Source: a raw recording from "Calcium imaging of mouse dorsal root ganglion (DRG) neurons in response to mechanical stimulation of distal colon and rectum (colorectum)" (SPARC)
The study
The authors image sensory neurons in thoracolumbar and lumbosacral DRG (T12 to S1) still connected to the colorectum ex vivo, in 32–34°C Krebs solution, while stimulating the colorectum mechanically and then chemically, to characterise colorectal afferents and map where they lie.

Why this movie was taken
It is one of many recordings, each covering one ganglion during one stimulus; nobody chose it for what it shows. This is the L2 ganglion of mouse 20200827 (zymosan group; the record does not explain the group). The stimulus, inferred from the file name, is probably graded colorectal distension (15 to 60 mmHg); onset times are not recorded. VGLUT2 neurons express GCaMP6f (brighter when calcium rises); widefield. Only a small share of the neurons serve the colon. Left: fluorescence as deposited, reduced in size. Right: same field, aligned, showing each spot's rise over baseline relative to its surroundings (black none, white 6%), lightly smoothed. It hides field-wide changes; focus shifts, movement or debris can light it up, and rings or crescents during shifts are probably dust. 175 frames, one in 7 of 1225, so brief events can be missed. No time stamps (complete recordings of this series last about 30 to 35 s) and no scale.

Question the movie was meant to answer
Do any neurons in this ganglion change their calcium signal during the recording, and if so where, when and how?

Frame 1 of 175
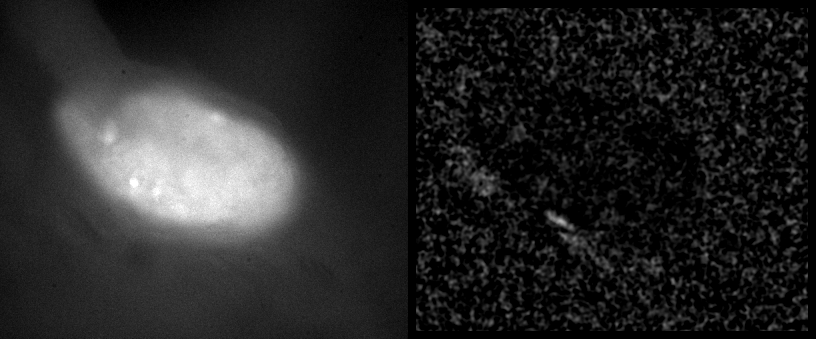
The L2 dorsal root ganglion holds the cell bodies of sensory neurons, packed in an oval swelling with a nerve or root trunk leaving one end. Each neuron sends one axon branch to the periphery and another to the spinal cord. Few, if any, of these axons probably reach the distal colon: tracing in mice found its neurons mostly at L6, fewer at S1 and T13–L1, a few at T10–12 and L5, and named none at L2 (PMC11263295). In colorectal axons, wall stretch is known to open mechanosensitive channels in the endings and trigger spikes. Spikes that reach the soma open voltage-gated calcium channels, and the calcium binds GCaMP6f, so firing appears as a quick rise and slower decay confined to a round cell body. The probable distension steps ask which somata, if any, do this.

At the start, the ganglion looks quiet. Its VGLUT2 neurons give a broad glow, blurred by out-of-focus cells in widefield, and a few somata near the trunk end and along one flank stand out. Their steady brightness could mean high resting calcium, strong GCaMP6f expression or a shallow position, and does not itself show firing. No discrete soma stands clearly above baseline. The one distinct rise is a thin streak along the ganglion's margin, not cell-shaped, so it probably reflects a small shift of the tissue edge. The fainter patch further along that flank is similarly unconvincing.

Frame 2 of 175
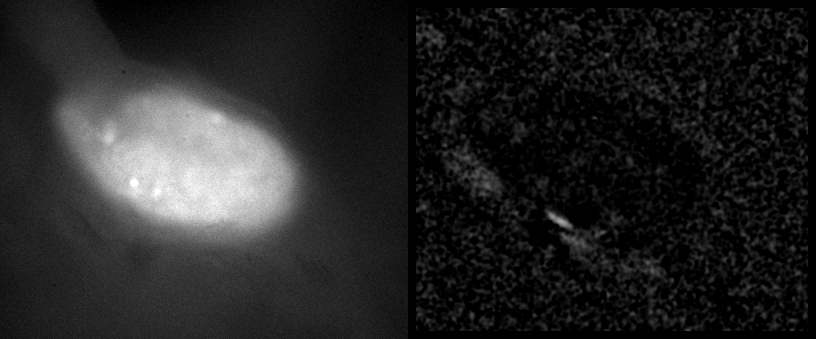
The ganglion's neurons stay quiet over this interval, probably about 0.2 s given the usual length of these recordings. No round, soma-sized rise has appeared, and the standing bright cell bodies near the trunk end and along the flank keep their glow. This weakens the idea that their brightness reflects ongoing bursts, although steady firing could hold calcium at a plateau that a rise-over-baseline measure would miss.

The thin streak on the margin persists, now with a darker patch beside it and a faint band following the same flank. A neuron filling with calcium should brighten as a compact disc, without a matching loss next door, so this pairing fits a slight displacement of the ganglion's edge better than firing. Colon-serving neurons, if present here, are either not yet being driven or are firing too little to lift somatic calcium detectably.

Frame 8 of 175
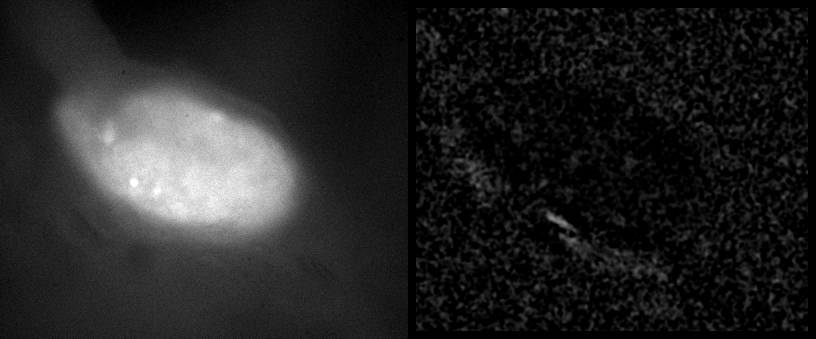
The ganglion's neurons remain quiet through this stretch, roughly 1.2 s if the recording has the usual length. No cell body rises as a compact disc, and the standing bright somata near the trunk end and along the flank keep their glow. That is long enough for a strong burst to show, because GCaMP6f rises within tens to hundreds of milliseconds, so any colon-serving neurons visible here are probably silent or firing only sparsely. Cells deeper in the ganglion could still be active but lost in the out-of-focus glow.

The marginal streak stays narrow and in place, dimming only slightly, while the faint band beside it thins and follows the ganglion's edge more closely. A soma or axon carrying a brief burst would be expected to peak and decay, so this steadiness again favours a small, lasting displacement of the edge or its sheath. Whether distension has begun cannot be told from the tissue.

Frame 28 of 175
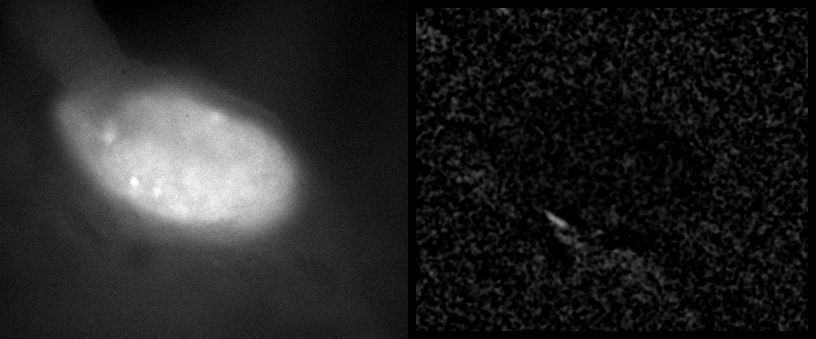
The ganglion's neurons stay quiet for roughly another 4 s, assuming the usual recording length. No cell body lifts above the flicker as a compact disc, and the somata that stood out at rest near the trunk end and along the flank hold their glow. Somatic GCaMP6f signals usually take several hundred milliseconds or more to decay, so a strong burst in a superficial neuron should have spanned several of these frames despite the sampling. Single spikes could still be lost in the glow of out-of-focus neighbours. Either the colorectum is not yet stretched, or any colon-serving neurons in view are below threshold or firing too sparsely.

The marginal streak persists without the decay expected after a burst, while the diffuse patch on the flank toward the trunk weakens unevenly and the band beside the streak becomes broader and patchier. These changes track the ganglion's edge rather than any soma, so slight tissue drift remains the likelier cause.

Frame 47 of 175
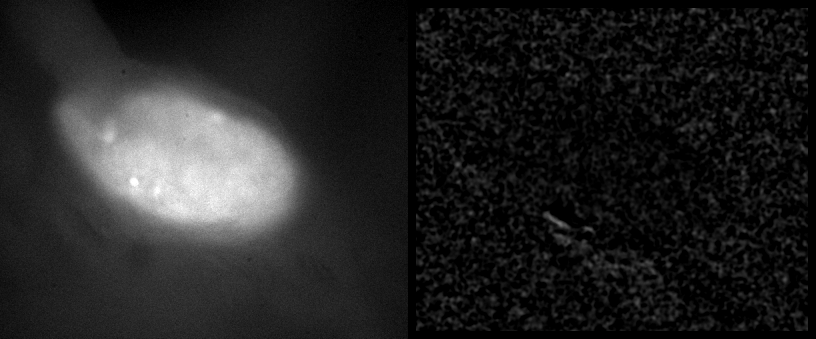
The trunk starts to slide while the ganglion's neurons show no detectable response over roughly another 3.5 s, assuming the usual recording length. No soma lifts out of the flicker as a compact disc that lasts from one sampled frame to the next, and the cell bodies that were bright at rest keep their glow. By now just over a quarter of the recording has passed, so either the colorectum has not been stretched enough to drive neurons in view, or colon-serving afferents here are absent, few, deep or firing too sparsely to load their somata with visible calcium.

From about frame 38 the trunk's border drifts relative to the ganglion, by roughly a tenth of a soma's width by the end. The flank streak thins and dims over the same frames, and a second short line lights up further along the margin, about two to three cell bodies away. One place losing signal as its neighbour gains, in step with the trunk, is what a strand on the surface or sheath would do if pulled along; a filling neuron would brighten across its whole soma. The faint patch on the flank toward the trunk has nearly sunk into the background, which argues against sustained firing there.

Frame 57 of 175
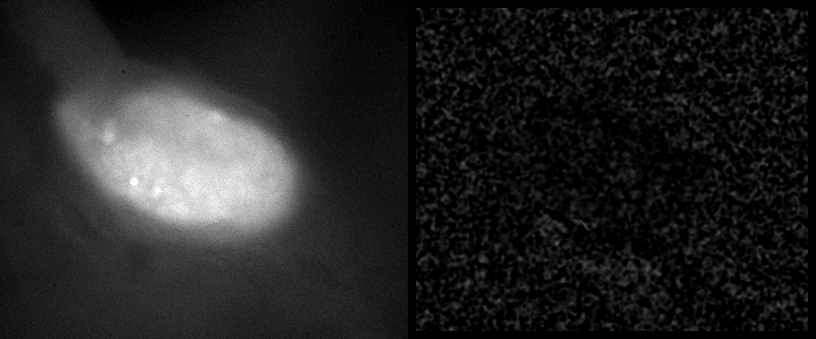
The trunk keeps sliding and the flank rearranges with it, while the ganglion's neurons still give no detectable response over roughly another 2 s, assuming the usual recording length. No compact, soma-sized rise holds from one sampled frame to the next, and the cell bodies that were bright at rest keep their glow. This extends the silence to about a third of the recording, with the same limits: deep cells or sparse spikes could still be missed.

The original flank streak loses most of its remaining strength, but the short line further along does not fade with it; it peaks near frame 53 and stays. My earlier reading of a lasting displacement needs correcting, because the edge is moving again. Decaying calcium could make the streak fade slowly, but would not hand the signal to a thin line a few cells away, in step with the trunk's border. A strand of sheath or surface tissue sliding along the flank as the trunk shifts is more probable.

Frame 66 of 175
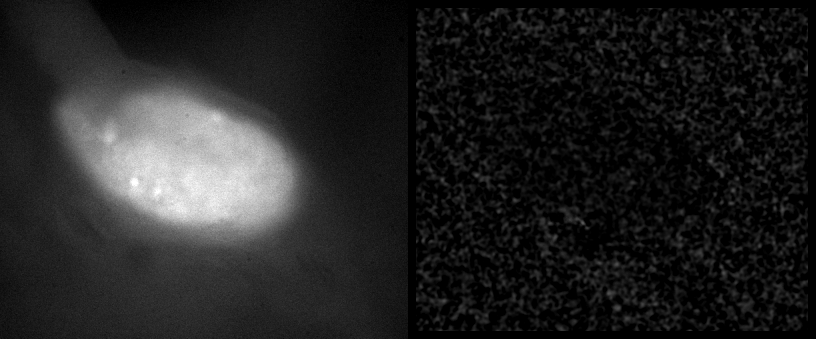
The trunk comes to rest and the ganglion's neurons remain without a detectable response for roughly another 1.8 s, assuming the usual recording length. The cell bodies that were bright at rest show no matching rise over baseline, and no other soma brightens as a compact disc that persists. Nearly two-fifths of the recording has now passed with no visible sign of a strong burst in a superficial neuron. Weak, sparse or deep activity remains possible.

The original streak has all but gone, while the short line further along the flank wavers and persists faintly. The line holding on as the trunk stops moving fits a strand that has been shifted to a new position better than calcium clearing from one cell. Faint flecks also appear at the end of the interval along the margin away from the trunk, outside the packed somata. They barely exceed the flicker, so they probably reflect noise or a slight edge shift rather than firing.

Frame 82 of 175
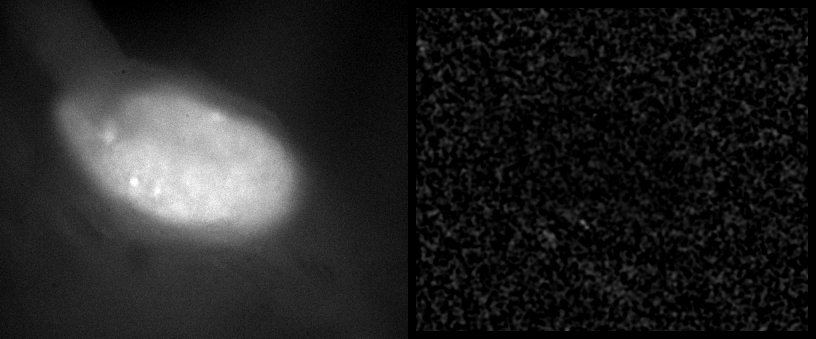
The ganglion's neurons stay without a detectable response for roughly another 3 s, assuming the usual recording length, so nearly half the recording has passed in silence. No soma, including those bright at rest, brightens as a compact disc across successive sampled frames. If distension has begun, it has not driven a superficial neuron hard enough to load its soma with visible calcium; if it has not, this is simply baseline.

The flecks along the margin away from the trunk do not recur in place, which supports reading them as noise. On the flank, the original streak does not return. The short line that replaced it holds its position, becomes a little clearer, and ends as a pair of specks, with a dim patch just outside the packed somata. That patch lacks a cell outline and barely exceeds the flicker. The trunk's border is also still, so a stationary strand of sheath or surface material fits the line better than firing.

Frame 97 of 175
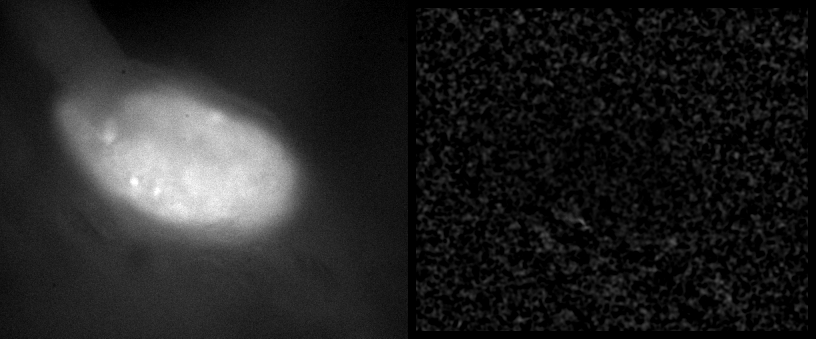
The ganglion's neurons still give no detectable response over roughly another 3 s, assuming the usual recording length, so the silence now extends past the midpoint. No soma, including those bright at rest, brightens as a compact disc across successive sampled frames. Strong, sustained drive to a superficial colon-serving neuron is therefore unlikely so far, though weak firing, deep cells or a stimulus that has not yet begun would look the same.

The short line on the flank takes on an oblique form, wavers and is still present at the end. Midway, a darker band opens beside it along the ganglion's edge, then fills back in. Paired gain and loss that reverses within about a second or two fits the edge or sheath shifting slightly and returning, whereas calcium entry should brighten a soma without dimming its neighbour. Late faint flecks further along the margin and beyond it barely exceed the flicker and have no cell outline, so they are not evidence of firing.

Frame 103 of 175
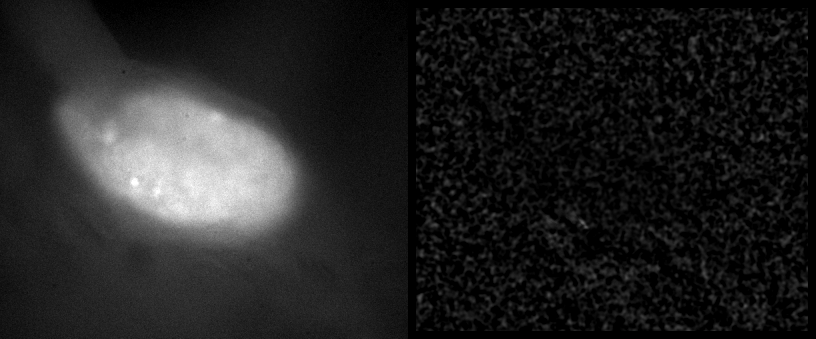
The ganglion's neurons give no detectable response over roughly another 1.2 s, assuming the usual recording length. No soma, including those bright at rest, brightens as a compact disc, so nearly three-fifths of the recording has now passed without a strong burst in a superficial neuron. This stretch alone is short, but it is long enough to catch the rise and early decay of a sizeable GCaMP6f signal.

The short line on the flank keeps its place and shrinks unevenly toward a small speck, consistent with the slight edge or sheath motion already proposed. A faint fleck further along the same margin stays near one spot for most of the interval, then sinks into the flicker. A weak calcium signal could fade like this, but the fleck lies at the ganglion's rim, has no cell outline and barely exceeds the noise, so I would not count it as a responding neuron.

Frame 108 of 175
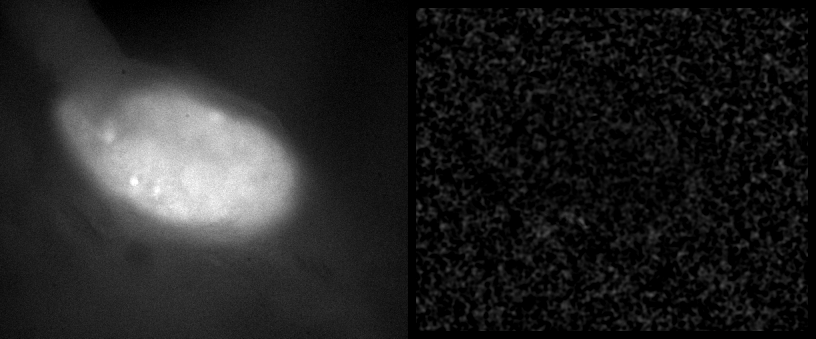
The whole ganglion shifts, by about a tenth of a soma's width away from the streaked flank, within roughly a second of the usual recording length, while its neurons still give no clear response. The cell bodies and the tissue beyond the far end move together while dust on the optics stays put, so this is real movement of the preparation. Distension tugging on the attached nerves could do this, but so could bath flow or the mount. None of the somata, including those bright at rest, brightens as a compact disc, so any drive reaching this ganglion is still too weak, or falls on cells too deep or too few, to show as somatic calcium.

A diffuse patch just outside the packed somata, beside the short flank line, becomes a little more distinct midway and then loosens again. A deep, defocused neuron could produce such a soft rise, but the patch lies beyond the main mass of cell bodies, has no stable outline and barely exceeds the flicker. Blurred light at the ganglion's edge shifting as the preparation moves is more probable. The line keeps its place without a burst-like rise and decay, so it adds no evidence of firing.

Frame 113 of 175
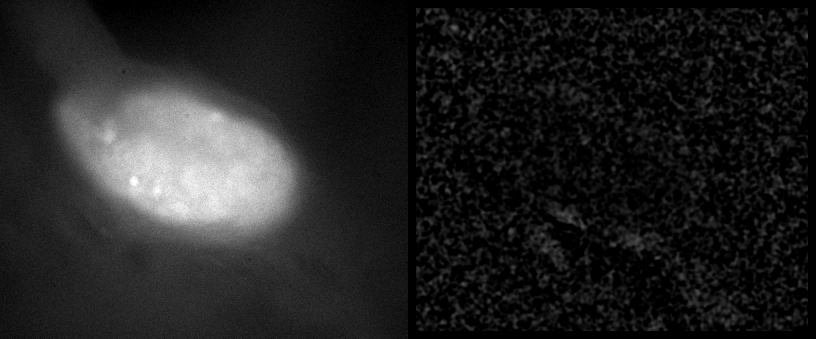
The tissue along the ganglion's flank starts to slide relative to its cell bodies, and the trunk begins a slow drift with it, while the neurons give no detectable response over roughly another second, assuming the usual recording length. The ganglion itself now holds the position it has just moved to. From about the second sampled frame, a wedge of signal broadens on the flank, nearer the original streak than the later line, and a dark band opens beside it along the edge. The patch outside the packed somata firms up instead of dispersing as before, and over the last two frames another soft patch grows further along the same margin.

Several rises building together along one edge, with a loss between them, are what a displaced border would produce; firing should fill separate somata without dimming the strip alongside. A blurred deep neuron could contribute to the newer patch, but it lies at or just beyond the rim and has no cell outline. The somata bright at rest show no matching rise. Distension tugging on the attached nerve could cause such a shift, but so could bath flow, and the movie cannot separate them.

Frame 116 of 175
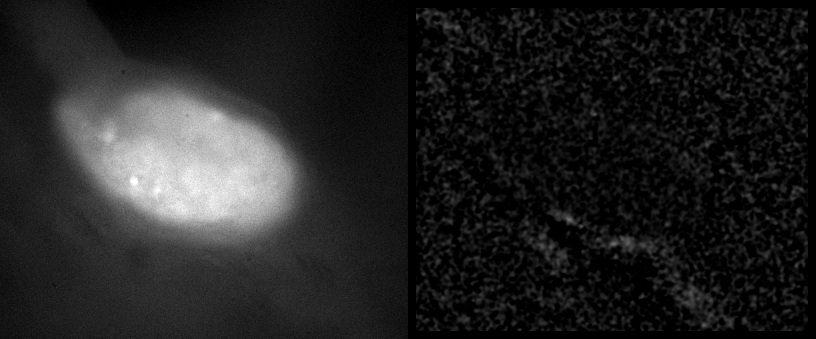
The tissue bordering the ganglion keeps moving relative to it, while the neurons still give no detectable response over roughly another 0.6 s, assuming the usual recording length. The soft patch at the rim strengthens and joins a diffuse band that runs off the ganglion into the dim tissue beyond its far end, and a loss deepens on the band's outer side. The flank streak narrows, but the patch outside it persists.

The growth is now mostly outside the ganglion, and the cell bodies hold their place, so neighbouring connective tissue or an out-of-focus nerve is the likelier mover. Active axons in a nerve could brighten a long strip, but would not explain the darkening alongside. The trunk at the opposite end is drifting over the same frames, which suggests one pull on the whole preparation. Traction from the colorectum could do this, though bath flow could too. Because that tissue is dim, slight movement makes a large percentage change.

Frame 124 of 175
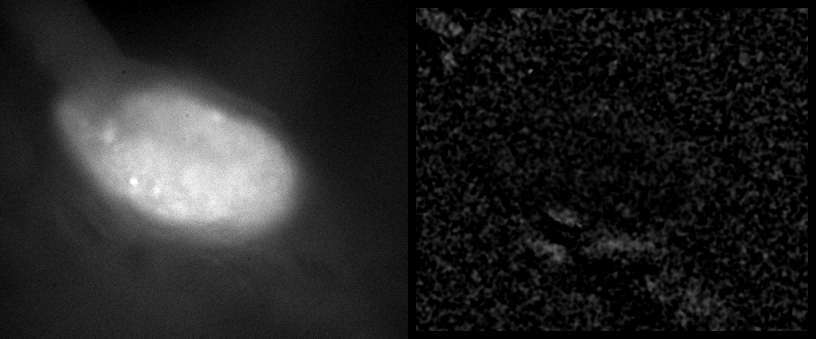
The trunk slides further toward its outer edge, and the ganglion's surroundings stay displaced relative to its cell bodies, while the neurons give no detectable response over roughly another 1.5 s, assuming the usual recording length. The rim patch draws out into a band along the margin, the patch outside the flank tightens, and the dark gap between them persists. The strip beyond the far end becomes more diffuse and partly separate from the band, but keeps its strength.

A rise builds gradually along the trunk's outer edge, far from the ganglion, while the opposite border dims and moves inward; by the end the trunk has shifted by about a third of a soma's width. Axons carrying spikes could brighten there, but they would not move the border or dim the other side. The trunk, flank and far-end tissue are therefore probably being pulled together. Distension could transmit such a pull, as could bath flow. No soma, including those bright at rest, rises as a compact disc, so there is still no sign of afferent firing.

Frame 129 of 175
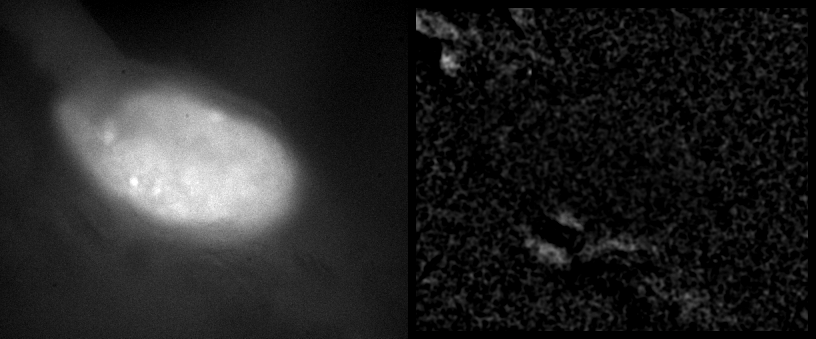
The trunk's sideways slide accelerates, while the ganglion's neurons give no detectable response over roughly another second, assuming the usual recording length. The trunk's border moves about as far in this second as in the previous three, ending roughly two-thirds of a soma's width from its mid-recording position. The rise on its outer edge strengthens steadily and condenses into a compact patch with a dark wedge beside it, and the opposite border loses signal. Conducting axons should brighten along their course inside the trunk without moving its outline, so this gain on the leading side and loss on the trailing side is displacement. A faint rise near the opposite border late in the interval lies within that moving outline and needs no separate source.

At the ganglion's rim, the flank streak and its outer patch strengthen and remain split by a dark gap, while the strip beyond the far end holds. The trunk is therefore being pulled furthest, with the flank moving in step. No soma, including those bright at rest, rises as a compact disc, and whether distension supplies the pull remains unknown.

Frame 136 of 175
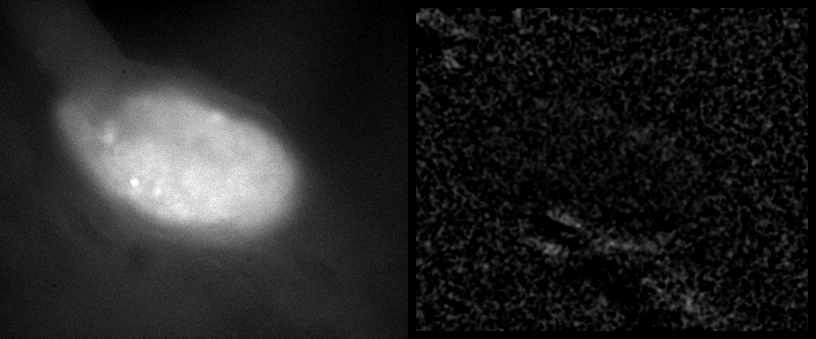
The trunk springs back toward its earlier position and the whole ganglion shifts with it, while the neurons still give no detectable response over roughly another 1.3 s, assuming the usual recording length. The trunk recovers more than half its displacement in well under a second, faster than it built, then lingers. Over the same frames the ganglion jumps by about a tenth of a soma's width toward the streaked flank, undoing its earlier shift. GCaMP6f can decay about this fast after a short burst, so the speed of the fading trunk patch alone does not exclude axonal calcium, but its coincidence with moving tissue at both sites does favour released tension.

The recovery is incomplete: the rim patch outside the flank dims, the flank streak narrows but remains, and the marginal band and the strip beyond the far end hold their strength. The far-end tissue may be moving separately from the trunk. No soma, including those bright at rest, rises as a compact disc, so afferent firing remains undetected.

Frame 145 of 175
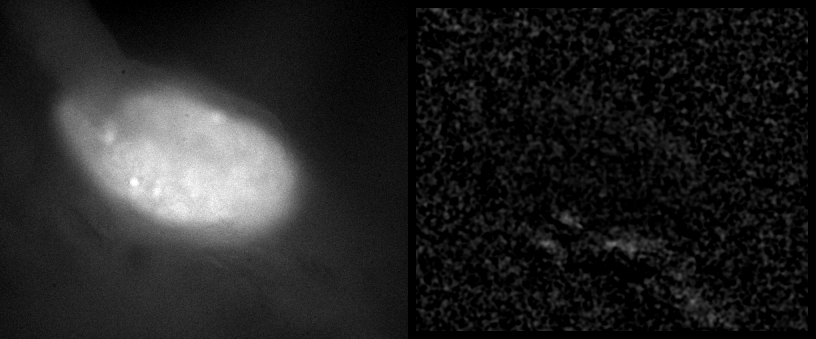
The trunk finishes settling while the ganglion's lower flank and the tissue beyond it stay displaced, and the neurons give no detectable response over roughly another 1.7 s, assuming the usual recording length. The remnant on the trunk's outer edge sinks into the flicker, so the trunk is back near its earlier position.

Along the flank, the streak and its outer patch keep a sharp dark gap between them for most of the interval. Then all three weaken together at the end, the gap filling as both rises shrink. Two active neurons could fade in step, but not while the strip between them recovers, so this supports one border relaxing. The neighbouring marginal band does not follow: it gathers into a brighter core with a loss on its outer side, and the strip beyond the far end persists. The ganglion's glow also begins to climb by a fraction of a percent, more along the margin opposite the flank, without any cell standing out; slight tilt or refocusing could do this, as could a diffuse calcium rise. No soma, including those bright at rest, rises as a compact disc.

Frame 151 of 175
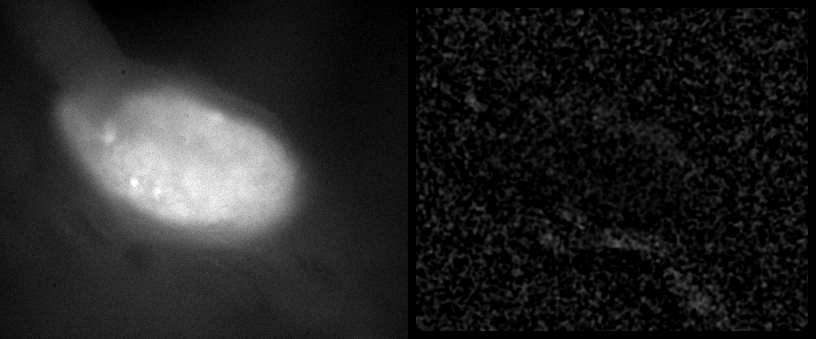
The ganglion's lower flank is relaxing toward baseline while its neurons give no detectable response over roughly another 1.2 s, assuming the usual recording length. The streak and its outer patch continue to weaken gradually, and the dark gap between them fills until only faint traces remain. The trunk returns fully to its mid-recording position over the same frames, which extends the coordinated recovery expected of tissue settling back.

The neighbouring marginal band loses its concentrated core and spreads into a more even strip, but the loss on its outer side persists, as does the strip beyond the far end. That border and its attached tissue therefore remain displaced. The soft rise along the opposite margin is slightly clearer late on, and a faint patch appears at the shoulder beside the trunk in the last frame. Neither has a cell outline. A weak, defocused neuron is possible at either site, but the shoulder patch is too brief to judge. No soma, including those bright at rest, rises as a compact disc.

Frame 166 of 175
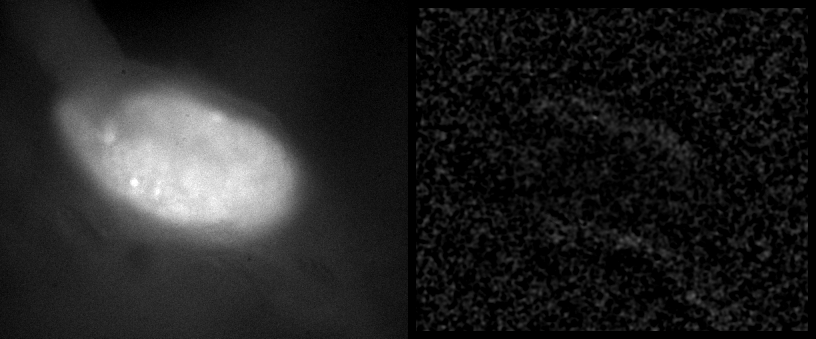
The ganglion's overall glow keeps creeping up, most along the margin opposite the flank, but its individual neurons give no detectable response over roughly another 3 s, assuming the usual recording length. Near frame 160 that side is about 1.5% brighter than at mid-recording and the flank side less than 1%, so the faint arc following the border is the strongest part of a broad change. Many defocused neurons loading slowly with calcium could blur into such a rise, but no cell outlines emerge and it has no burst-like onset. Fine texture in the ganglion sharpens slightly over the same period, so tilt or a small focus change is likelier.

The flank-side band wavers and ends weaker, and the strip beyond the far end declines slowly. Its thinning to a speck at the end falls in a brief dimming of the whole field, so it is weak evidence that this tissue is relaxing. The shoulder patch beside the trunk lingers faintly, flickers and is lost, without a cell outline. No soma, including those bright at rest, rises as a compact disc.

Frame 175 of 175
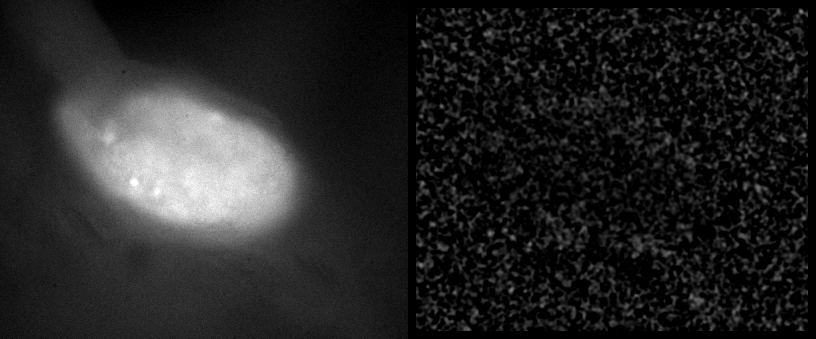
The recording ends with no detectable calcium response in any individual L2 neuron over the final stretch of roughly 1.7 s, assuming the usual recording length. The ganglion as a whole ends about 2% brighter than at mid-recording along the margin opposite the flank and about 1% toward the flank. The opposite arc holds without resolving into cell outlines, and the flank-side band tightens briefly with a loss on its outer side. The strip beyond the far end is still present once the brief field-wide dimming ends, so that tissue has not returned to its earlier position. Slight tilt or focus drift fits these broad bands better than firing, though a slow calcium rise in many blurred cells cannot be excluded. In the last frame the flicker is stronger everywhere, probably from the processing, so the bands' fading there is not evidence of recovery.

Across the movie, no soma, including those bright at rest, rose as a compact disc, while the clearest changes followed tissue borders that moved with the trunk. In DRG somata a single spike usually lifts GCaMP6f by more than 3% and takes 1–2 s to clear (PMC6513768), so few or no superficial colon-serving neurons here were probably driven strongly. Deep cells, sparse spikes or an ineffective stimulus remain possible, and colon neurons may be very rare at L2.

